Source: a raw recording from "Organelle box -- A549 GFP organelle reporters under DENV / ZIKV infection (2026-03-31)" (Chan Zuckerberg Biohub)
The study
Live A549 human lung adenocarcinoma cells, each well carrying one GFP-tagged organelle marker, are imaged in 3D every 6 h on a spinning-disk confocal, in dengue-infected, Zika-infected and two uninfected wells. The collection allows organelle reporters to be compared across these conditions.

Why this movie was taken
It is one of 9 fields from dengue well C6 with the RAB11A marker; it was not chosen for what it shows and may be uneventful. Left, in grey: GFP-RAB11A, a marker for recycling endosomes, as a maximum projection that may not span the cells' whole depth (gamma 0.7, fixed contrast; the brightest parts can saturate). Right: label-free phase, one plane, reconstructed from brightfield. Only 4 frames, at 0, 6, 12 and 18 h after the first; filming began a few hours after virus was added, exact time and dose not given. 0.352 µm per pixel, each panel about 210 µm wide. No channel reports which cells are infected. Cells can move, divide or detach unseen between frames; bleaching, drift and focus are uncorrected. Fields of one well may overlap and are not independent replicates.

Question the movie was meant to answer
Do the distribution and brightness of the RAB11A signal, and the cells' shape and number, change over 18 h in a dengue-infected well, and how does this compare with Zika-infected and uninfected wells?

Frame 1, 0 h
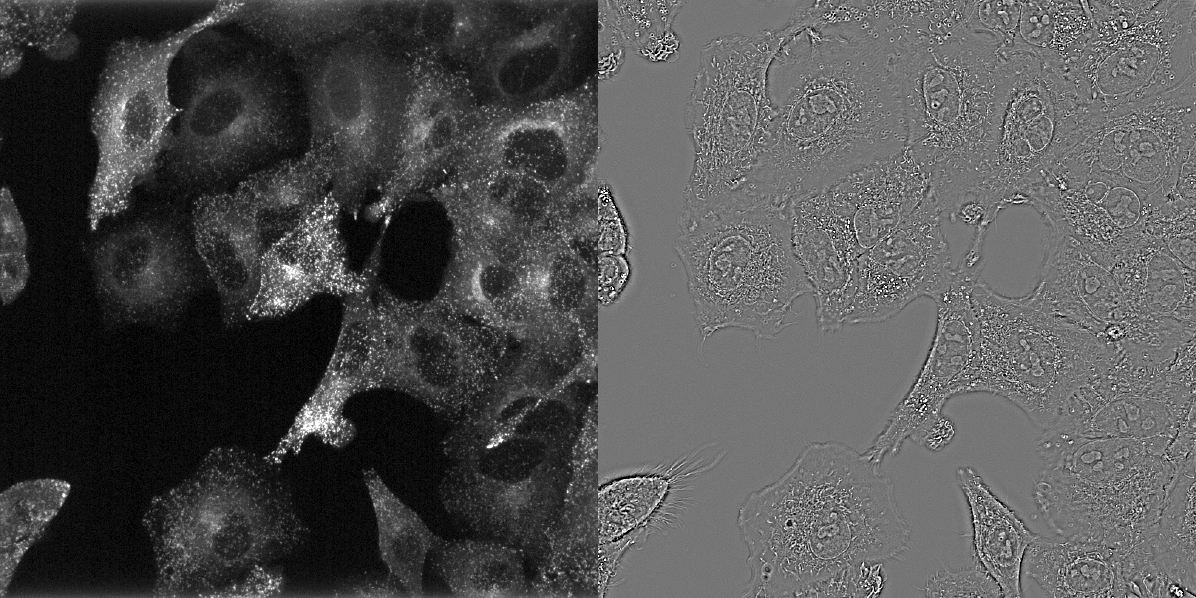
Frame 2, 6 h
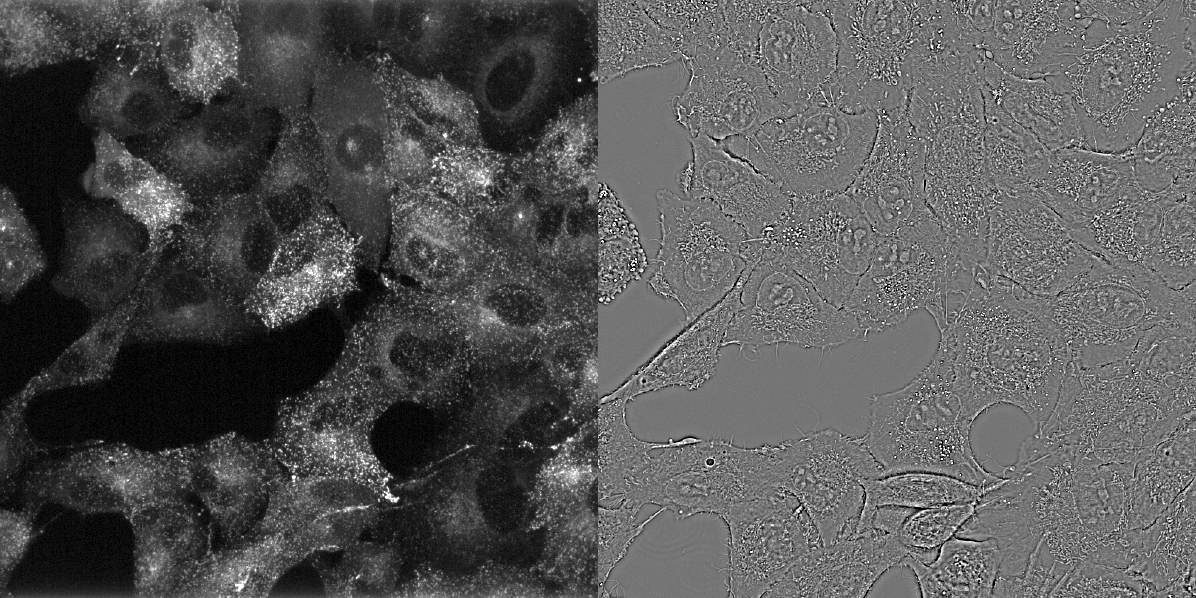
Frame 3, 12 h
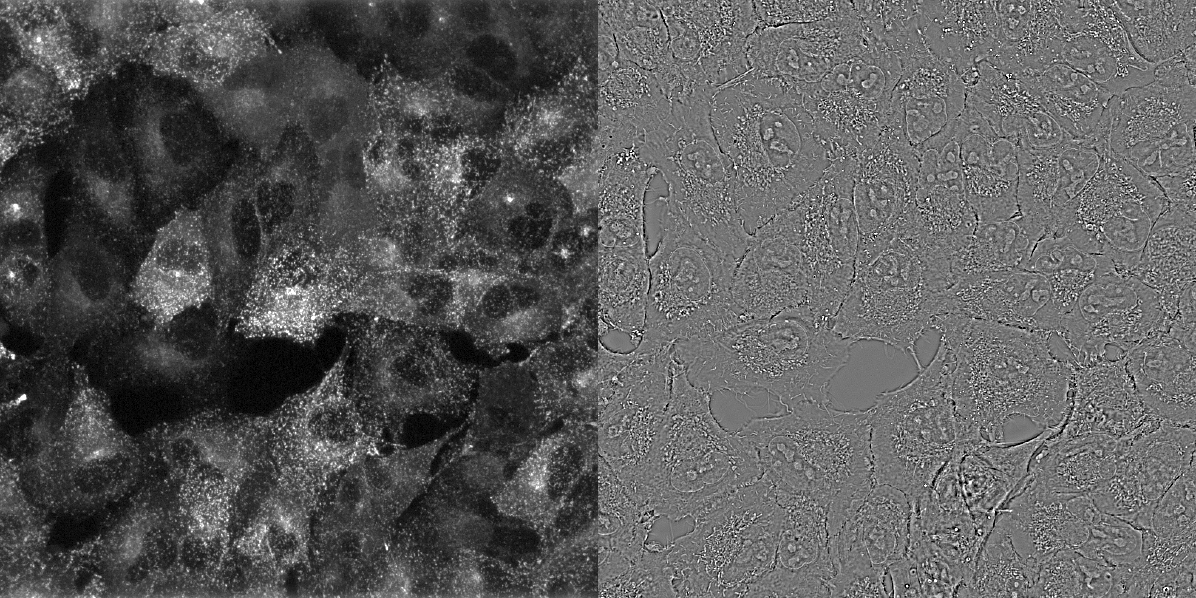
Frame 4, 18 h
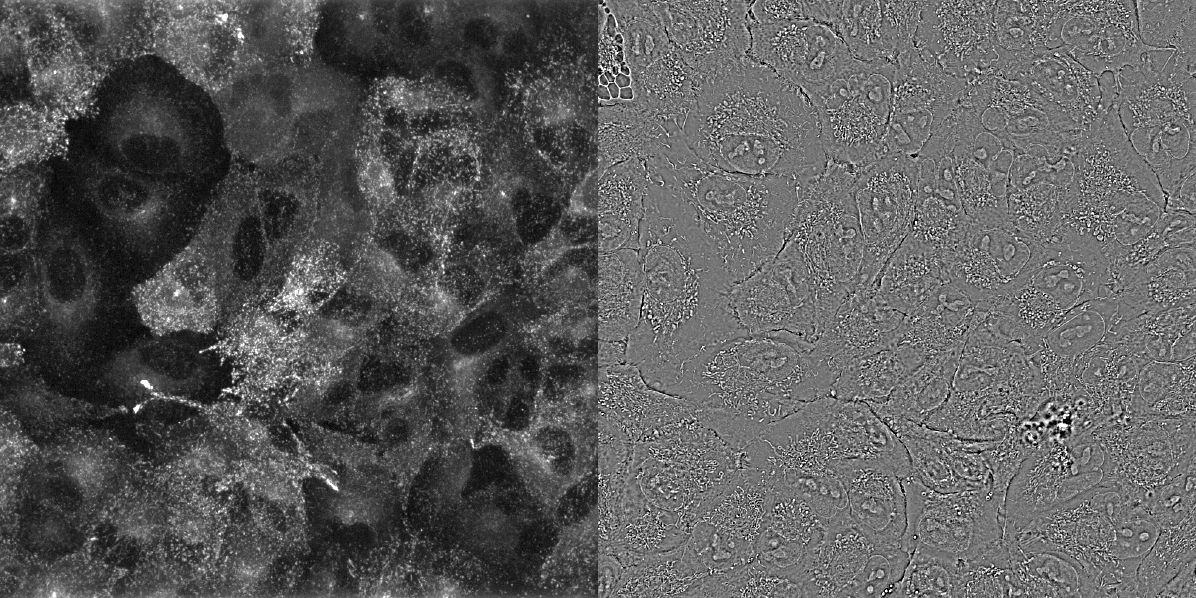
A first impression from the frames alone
Thin RAB11A-rich processes with bulbous tips form within 6 h and run along or over neighbouring cells. Frames: the 18 h processes along the dim cell are absent at 12 h, when that site was gap and thin cytoplasm. They are about 35 µm long, beaded with puncta, and end in very bright swollen tips. Similar thin bright strands appear elsewhere at 0 and 6 h, so this recurs. Inference: the cells may be pushing out protrusions fed by recycling vesicles, leaving tails whose tips hold stranded vesicles, forming intercellular bridges, or shedding migrasome-like bodies. The tips are as bright as the densest juxtanuclear compartments, which is more than a thin volume of cytoplasm should give. The direction of growth and the parent cell are unknown. Similar tips occur in uninfected fields, so infection is not implied.

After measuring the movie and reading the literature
Bright recycling-vesicle signal at some cell ends
A few ends of lung cancer cells, some of them thin strands crossing neighbouring cells, carry very bright recycling-compartment signal; bright ends also occur in uninfected wells, and the same kind of build-up is already published in another cell line.

The tests that would decide this finding cannot be run here: there is no membrane or free-GFP reference, no z-stack, and only one frame per six hours. What follows is therefore about position and brightness, not cause.

Thin RAB11A-positive processes with bright tips are present. At 18 h a forked process of 27-29 µm crosses a dim cell at the closed gap, and another of about 30 µm lies to the lower right. Two of three tips are new at that place since 12 h; the third site already held signal. A 32 µm strand is present at 0 h. The 6 h example is partly wrong, mixing a bright cell corner with mostly dim tails of spindle cells. Tips are elongated rather than bulbous.

Are the tips rich in RAB11A? Evidence is mixed. Rounded cells, presumably the thickest, average 0.09-0.30, dimmer than the tips, but peaks inside them reach 0.55, near the 0 h tip at 0.60. Twenty-two bright ends are a median 5.9 times their surroundings, yet 98 other bright spots give 4.4 by the same measure, so much of that is selection. Against the brightest other spot nearby, tips are 1.33 times as bright, 20 of 22 above it. Ends picked by shape give about 1.5, with 2 of 22 above 4. So bright ends are a minority, comparable to juxtanuclear compartments. Vesicle clustering and compacted membrane both remain.

Bright ends appear in 5 of 5 other movies, including 4 of 20 brightest spots in each uninfected field, the same as the main field. The narrower form, a thin process crossing a neighbour, accounts for only 4 of the 22 and for none of the 8 uninfected ends. Those fields are sparser and numbers are small; I claim neither a virus effect nor its absence for that form.

Projection could create the appearance of lying over a cell, and can stack vesicles into a brighter spot; saturation limits every ratio. Direction is unknown: one Zika-well end becomes a fan-like margin, others resemble tails. The simplest account is ordinary ends of moving cells, some with gathered vesicles or membrane.

The record has no paper. The nearest result I opened, PMC7320071, shows GFP-RAB11 at protrusion tips of spastin-depleted HeLa cells. Rab25 vesicles at the front can drive protrusion (PMC12227070). What is left as new is small: a minority of A549 ends, without that depletion, some crossing neighbours.

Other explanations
1) Trailing tails with stranded vesicles, about 0.35 as typical direction: tapered tails and retraction fibres in phase (DENV_5 6 h). Against as a general rule: a ZIKV_0 tip at 6 h is a fan-shaped bright margin at 12 h.
2) New protrusions fed by recycling vesicles, about 0.35: fits the rise to the tip; advance never seen.
3) Compacted or folded membrane, or local height at a contracted end: about 0.4 as the main cause of brightness or a large contributor; untested. Diffuse thickness alone is disfavoured by the dim rounded cells, but only in part.
4) Nanotubes or intercellular bridges, below 0.1: the processes are wide, taper from a cell and appear to end blindly in projection; hidden continuity in z is possible. One thin thread in ZIKV_0 at 0 h spans a gap without a bright tip.
5) Migrasomes, below 0.1: tips are attached, elongated, up to 6 µm, with no detached trail seen.
6) Debris, below 0.1 for the 0 h and 18 h main tips (no refractile object there). It is possible for some others: granular objects sit near tips in ZIKV_5 at 0 and 18 h.
7) Virus effect: not supported, not excluded. Bright ends occur at 4/20 in each uninfected movie and 4/20 in the main one; one well per virus, no infection marker. The thin overlying form was 4 of 14 infected-well tips against 0 of 8 uninfected, confounded by crowding and not tested.

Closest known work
PMC7320071 (opened, passages), the nearest: spastin-depleted HeLa cells grow long protrusions, GFP-tagged RAB11 accumulates at the tip (Fig. 1h caption suggests this), and RAB11 was at the tip in every protrusion analysed, with transferrin receptor, SNX1, RAB5 and RAB7. Same: RAB11 at protrusion tips in a human cancer cell line. Differs: induced by depletion; not A549; not about crossing neighbours. Left as new: only that it is seen in a minority of ends of A549 cells without that depletion, some crossing neighbours.
PMC12227070 (opened, passages): Rab25 vesicles at the leading edge; magnetic relocation drives local protrusion in A2780. Related Rab, direction tested.
PMC10323252 (opened, passages): Rab11a-associated proteins enriched for leading-edge and adhesion terms.
PMC5739595 (opened, passages): the Rab11 effector RCP supports A549 motility; no RAB11A tips in the passages read.
PMC5383037 (opened, passages): proposes Rab11 traffic to PC12 neurite tips.
PMC6180646 (opened, passages) and PMC10427768 (opened, passages): Rab11 pathway in nanotubes; HGF-induced nanotubes in A549.
PMC11473597, PMC5674152 (not opened, search text only): migrasomes on retraction fibres.

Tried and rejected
Raw-data handling: maximum projection can lay a process from one height over a cell at another, stack vesicles from several heights into one bright spot, and make an apparent end or fork; so 'over' and the exact brightness may be products of projection. It would not by itself make a 30 µm continuous strand that also changes between frames. Fixed contrast and gamma were inverted before measuring, but 31-89% of tip pixels saturate, so ratios of saturated spots are compressed and sizes inflated. Size reduction blurs thin strands. Drift up to ~10 px was allowed for with a 12-px window.
Rejected: 5.9x as proof of enrichment (controls); growth; infection link. Following 13 tips: none clearly stayed as fixed debris; one clue to direction. Tracing the 18 h right process to a refractile cell at 12 h near (375,485): suggestive only. Gallery scoring was shuffled but done after seeing the fields, so weakly blind; no statistics. The ratios use neighbourhoods, not segmented parents.

